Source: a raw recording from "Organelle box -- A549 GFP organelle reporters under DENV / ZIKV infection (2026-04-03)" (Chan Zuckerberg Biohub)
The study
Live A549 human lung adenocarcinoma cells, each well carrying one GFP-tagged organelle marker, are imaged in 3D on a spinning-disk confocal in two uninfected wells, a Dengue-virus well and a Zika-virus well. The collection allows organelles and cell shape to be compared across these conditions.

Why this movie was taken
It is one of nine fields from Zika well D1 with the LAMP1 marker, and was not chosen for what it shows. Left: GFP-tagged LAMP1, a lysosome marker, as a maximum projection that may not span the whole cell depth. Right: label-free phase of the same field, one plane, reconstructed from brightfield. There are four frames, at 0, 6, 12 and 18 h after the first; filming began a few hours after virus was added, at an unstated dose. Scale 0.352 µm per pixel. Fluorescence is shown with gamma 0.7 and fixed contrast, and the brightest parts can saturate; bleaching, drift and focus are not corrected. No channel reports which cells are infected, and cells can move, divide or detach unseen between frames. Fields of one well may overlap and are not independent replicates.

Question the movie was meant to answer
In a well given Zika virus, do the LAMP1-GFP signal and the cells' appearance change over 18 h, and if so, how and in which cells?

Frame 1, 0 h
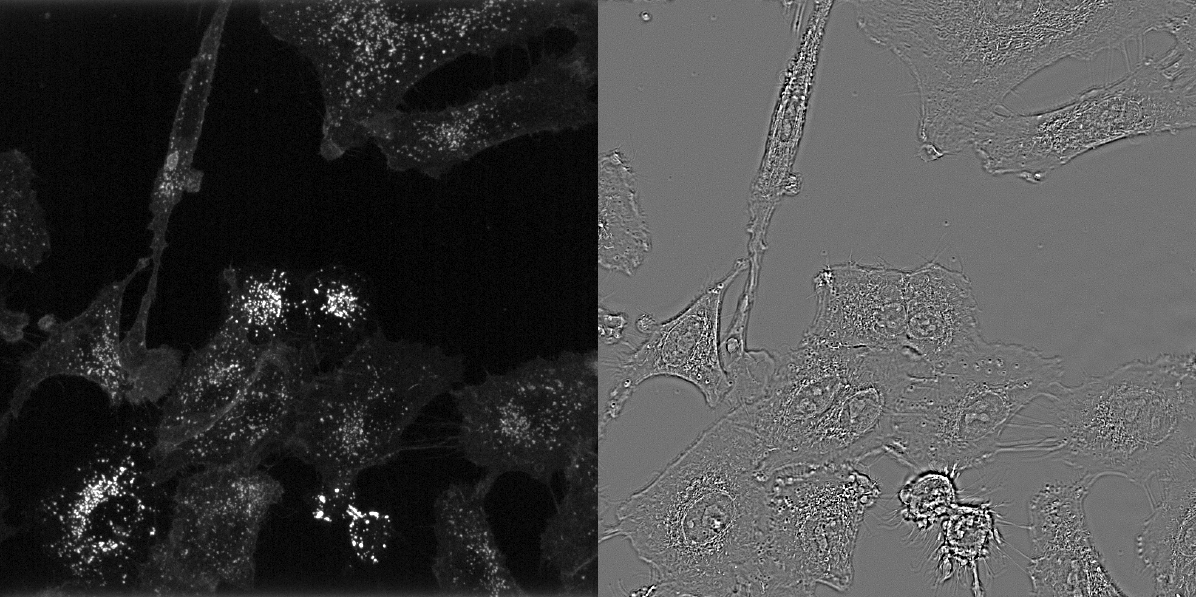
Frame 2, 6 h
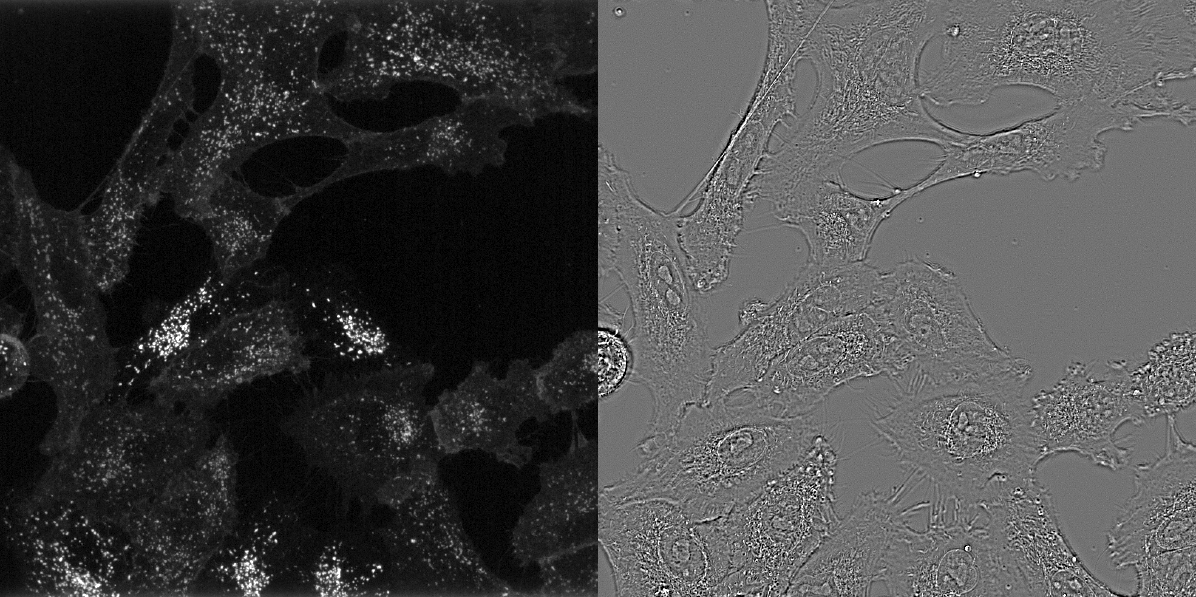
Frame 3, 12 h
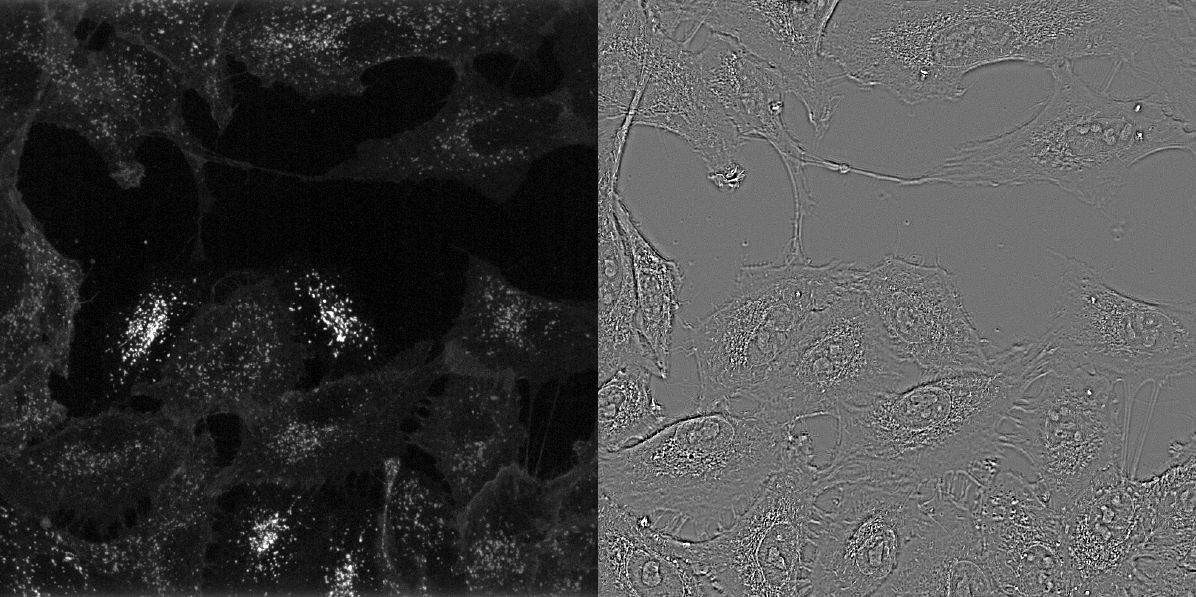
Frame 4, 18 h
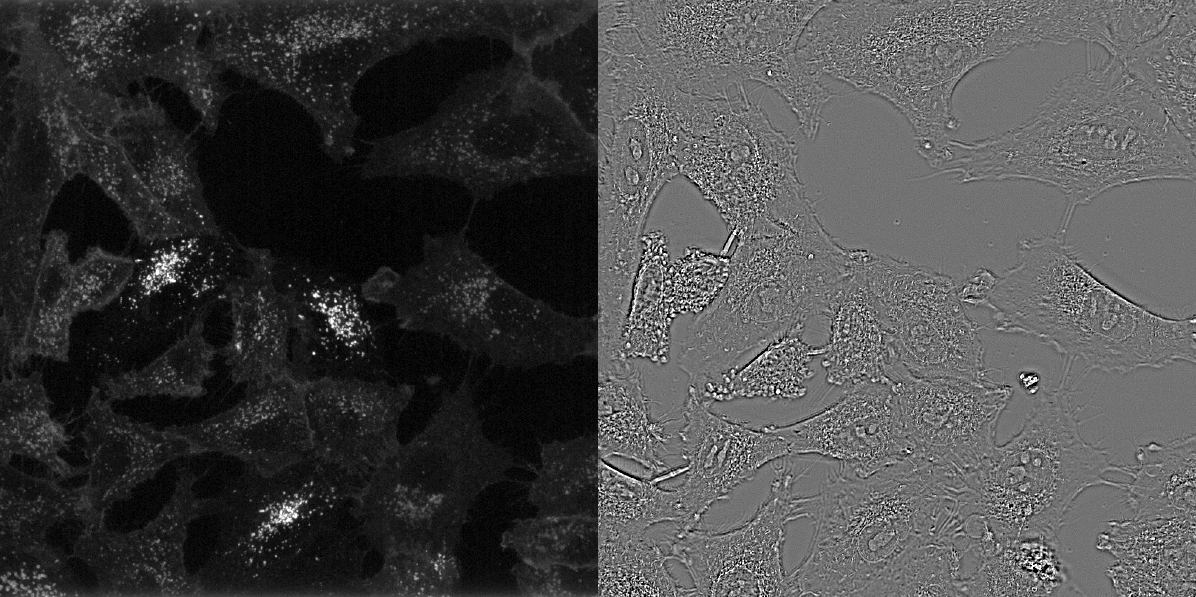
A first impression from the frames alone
A minority of cells has very bright lysosomes but unusually little surface LAMP1 haze, and the state lasts 18 h. Seen: a few cells hold dense, intense LAMP1 puncta while their cell bodies are darker than those of ordinary neighbours, and the central pair keeps this look in all four frames. Notes put their haze at about a third to a half of other cells. Knowledge: LAMP1 reaches lysosomes directly or via the plasma membrane, so simple overexpression would be expected to raise both pools. Inference: these cells may route LAMP1 more directly, clear the surface faster, degrade GFP-LAMP1 less, or hold autofluorescent lysosomal material with little reporter. Similar cells occur in an uninfected field, so the virus is not required.

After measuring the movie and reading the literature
Rare cells: bright lysosomes, low surface-like LAMP1 haze
In a lung-cancer cell line glowing with a lysosome marker, a few cells have much brighter lysosomal dots than their neighbours but less of the marker spread over the cell; a pair followed by position kept this look for 18 hours, and three similar cells were seen in an uninfected well, so the virus is not needed.

The cause of these cells could not be tested: there is no empty channel, GFP-free control, genotype or LAMP1 stain. What follows separates what is seen from what is guessed.

Seen. LAMP1 marks lysosomes and passes partly over the cell surface. Most cells here show modest dots plus an even haze. A few show much brighter dots on a darker body. In the main movie's central pair, haze measured away from dots, inside the phase outline, was below every ordinary region of the same frame in 8 of 8 cell-frames, at roughly 0.3-0.6 of normal. That agrees with the first reader. Across all bright regions, 18 of 20 fell below the lowest of 29 ordinary regions, but only 4 of 20 were under a third of normal and 2 overlapped. So the haze is reduced, and nearly absent only in a few cells; in two it fell to background far from dots while a neighbour did not. Dots in the main and uninfected bright cells peaked at 534-995 against 169-392 in ordinary regions, with clipping at the top.

The pair kept this look for 18 h, identity inferred by position; summed dots did not decline, though peak brightness did. Three such cells sit in an uninfected well, so the virus is not required. Two of five other movies show no clear case; a Dengue field has one weaker cell with ordinary dot brightness, and cells at the edge of a Zika field are unresolved.

Could the processing cause it? Clipping understates dot brightness. Maximum projection may under-count haze, but both cell types share frames. A rounded bright cell lacks the GFP rim and fibres that a rounded ordinary cell has (one of each).

Inferred. Haze as surface LAMP1 is supported by those rims, not stained. I favour a heritable variant of the reporter line (~0.5), because the cells come in adjacent pairs and do not visibly switch. Dots hold 0.63-0.71 of the signal in three bright cells against 0.25-0.37 in seven ordinary ones, but totals are clipped, so relocation is not separated from higher expression. Intermediate haze values count against two clean types. Autofluorescence (~0.22) or a trafficking state (~0.18) remain open.

Literature. No paper accompanies the record. The nearest opened paper, PMC13193097, shows that sorting defects raise surface LAMP1, the opposite direction. I found no report of such a minority. Practical value: these cells can dominate field-average LAMP1 brightness and should be set aside when comparing wells. An empty channel and surface-versus-total LAMP1 staining would decide.

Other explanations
1. Autofluorescent lysosomal material in cells with little reporter (~0.22). For: far haze reaches background in 2 cells. Against: loss of reporter alone cannot make dots brighter than labelled ones, so a second trait is needed; summed puncta not declining. Phase texture at puncta was not informative. Needs an empty channel.

2. A non-genetic cell state with different LAMP1 routing, clearance or degradation (~0.18). For: shift in puncta fraction, intermediate cells. Against: pairs and 18-h persistence, though a stable state could look the same.

3. Uptake of GFP or bright debris (~0.04). Against: many similar puncta in adjacent cells, no decline in summed signal.

4. Display, projection or thickness artefact as the main cause (~0.04). Clipping hides, rather than makes, puncta contrast. Maximum projection can under-count haze and cannot be undone, but bright and ordinary cells share frames. Rounded bright cell: no GFP rim or fibres; rounded ordinary cell: both; n = 1 each, different wells.

5. Virus effect (~0.02): three cells in uninfected well A1.

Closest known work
Nearest: PMC13193097 (opened, passages read). Newly made LAMP1 travels mostly via the plasma membrane; Arl8b loss raises surface LAMP1 through Rab11a recycling. Same: surface-lysosome balance depends on sorting. Differs: induced, opposite direction, population averages. Left as new: only the description of a spontaneous bright, low-haze minority in this reporter line.

PMC11809577 (opened, passages read): LAMP1 mostly on late endosomes and lysosomes, small surface pool; no such dichotomy.

PMC12419843 (opened, passages read): surface LAMP1 is near undetectable in healthy cells and raised in senescent ones; antibody staining, other cells.

PMC12393879 (opened, passages read): C-terminal GFP alters emerin trafficking; a precedent for tag artefact, not LAMP1.

PMC11868546 (LAMP1 trafficking in neurons; seen in search 31, not opened).

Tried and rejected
My first draft said 'almost no surface LAMP1' as a general statement; the count (4 of 20 below a third) does not support it. Overexpression alone: within the main pair haze is low despite bright puncta, but extra expression combined with relocation is not excluded. Virus: cells in well A1. Radial puncta profile: slightly steeper in bright cells, confounded by haze and by excluding saturated puncta. Phase granularity at puncta: no clear difference. Automatic cluster flags also mark ordinary thin edges and rounded cells, so not used as counts. The first DENV_5 background box was contaminated (23.1; nearby empty 7-9); corrected in a check. Two early ordinary boxes included cell-free area, giving falsely low far-haze (6.3 and 1.5); the phase-texture mask in a check reduces this, though neighbouring cells may overlap in some regions.

